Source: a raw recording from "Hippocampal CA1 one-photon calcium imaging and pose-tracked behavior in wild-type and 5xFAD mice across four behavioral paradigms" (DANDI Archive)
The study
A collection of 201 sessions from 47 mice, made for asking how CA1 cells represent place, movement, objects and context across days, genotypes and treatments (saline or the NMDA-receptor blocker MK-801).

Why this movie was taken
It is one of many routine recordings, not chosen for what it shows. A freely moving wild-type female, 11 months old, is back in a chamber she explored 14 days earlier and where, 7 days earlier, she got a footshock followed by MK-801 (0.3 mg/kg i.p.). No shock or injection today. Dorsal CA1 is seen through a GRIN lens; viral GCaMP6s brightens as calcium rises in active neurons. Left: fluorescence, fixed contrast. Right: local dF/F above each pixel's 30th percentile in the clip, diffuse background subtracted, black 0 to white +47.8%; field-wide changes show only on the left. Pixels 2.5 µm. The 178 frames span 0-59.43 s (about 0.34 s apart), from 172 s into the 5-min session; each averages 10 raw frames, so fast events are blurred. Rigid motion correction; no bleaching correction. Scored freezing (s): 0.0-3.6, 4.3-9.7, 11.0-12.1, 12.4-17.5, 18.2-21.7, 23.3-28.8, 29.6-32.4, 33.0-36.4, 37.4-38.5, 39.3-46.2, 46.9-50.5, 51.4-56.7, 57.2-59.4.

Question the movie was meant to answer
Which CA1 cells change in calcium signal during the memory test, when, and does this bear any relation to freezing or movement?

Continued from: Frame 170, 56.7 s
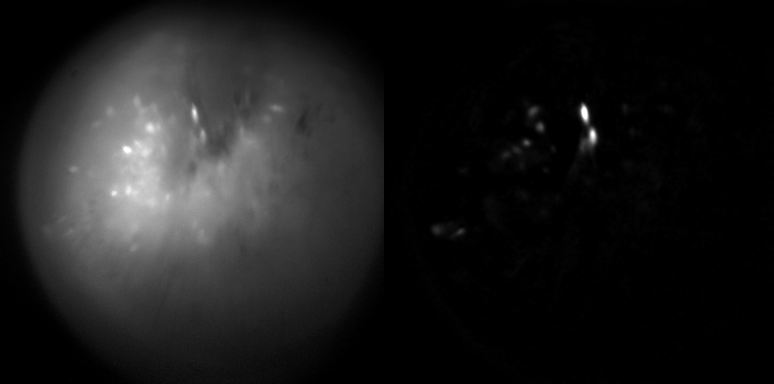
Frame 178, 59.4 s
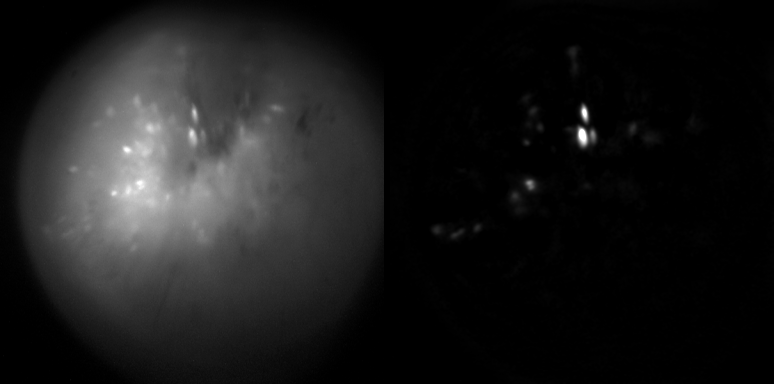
CA1 adds a third strongly active neuron to the vessel-side cluster as the mouse makes a last brief movement (56.7-57.2 s) and refreezes. It lies beside the lower-right soma, where a faint patch was already present at 56.7 s. It is distinct by 57.1 s and at the top of the dF/F scale by 57.4 s, while the lower-right soma dims and the upper one narrows. Such different time courses favour three neurons. The new soma lies close to the lower cell of 33.2 and 41.3 s but about 10 µm from its 41.3 s position, roughly one soma width, so it could be that cell or a fourth. The downward fan fades as the new soma brightens, so it is unlikely to be that cell's dendrites. Short side extensions brighten and fade with it, probably processes or scattered light.

By 57.4-57.8 s a paired signal above the shadow and a cell-rich-area neuron also switch on. The pair fades, whereas the neuron peaks near 58.1 s and persists. A second outer cell and a weak site across the shadow join by 58.8-59.1 s, well into freezing. Strong bursts often fall near movement-freeze transitions, but activity also starts within freezes, so this clip shows no simple freezing code.

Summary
CA1 pyramidal cells burst when their combined inputs drive them strongly. Calcium then enters and GCaMP6s brightens, fading over seconds. Throughout this clip a sparse, changing set of cells is active, though the mouse freezes for about 83% of it. Cells active at 0 s fade, and others take turns across the cell-rich area, the far flank and the outer group. The largest bursts come from a cluster beside the vessel shadow, starting near 13.1, 33.6, 47.0, 55.4 and 57.1 s.

At least three neurons make up that cluster. The lower-right one bursts at 13.1 and 55.4 s, each time with the same downward fan, probably its dendrites. The upper one, about 59 µm away, bursts at 33.6 and 47.0 s with its own curved band. A lower one is active more weakly at 32.9 and 41.0 s and is either the cell that bursts at 57.1 s or its close neighbour. A diffuse glow rises by 6-18% at 11 of the 12 breaks in freezing, usually peaks 0.4-2 s after the break, and recedes during freezing.

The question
Partly answered. The movie shows which cells change and when: the vessel-side neurons, the compact upper cell (9.4, 18.5, 23.8, 28.2, 31.2 s) and the far-flank neuron (26.9, 34.2, 38.3 s), among others. It shows no simple freezing code: about four in five onsets begin during freezing, no more than the time spent freezing predicts. Some start deep within freezes (31.9, 48.7, 55.4 s), one cell rose just before the 9.7 s movement, and two began during movement (36.9 s). The strongest onsets do gather around refreezing: about two-thirds of the 22 largest fall from 0.3 s before to 1 s after it, against one-third expected if the scoring is slid along the clip. That is suggestive only, because it is one minute, the window was chosen afterwards, and most stops closely follow a movement. Movement most consistently accompanies the glow. Nothing here isolates memory, the shock or MK-801.

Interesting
1. Three neighbouring vessel-side neurons burst at different times, then are bright together at 59.4 s. They could share input, or simply be visible through a clearer patch of tissue. That they are separate cells is fairly certain; shared drive is a guess. Source extraction and shuffled pairwise correlations against distance, over the whole session, would test it.

2. Calcium decays differ between neighbours. The lower-right neuron halves in about 3.4 s after 13.4 s, much like other strongly active cells, but the upper one takes about 6 s after its first burst and is still raised 13 s later, and the far-flank neuron takes about 9 s after 38.6 s. These slow cells may keep spiking, or clear calcium slowly because of high GCaMP expression or poor health. The long decays are clear, the cause is not. Deconvolving raw frames, and checking baseline brightness and other sessions, would help.

3. The glow brightens nearly the whole field, follows body motion and often outlasts it. It might reflect neuropil input linked to arousal, blood flow or axial shift. Sideways shift is an unlikely cause, since it stays below half a micron after motion correction and is unrelated to the glow; the lens-edge arcs follow the glow. The recurrence is convincing, the neuronal origin uncertain. An accelerometer and a calcium-independent reference channel would separate these.

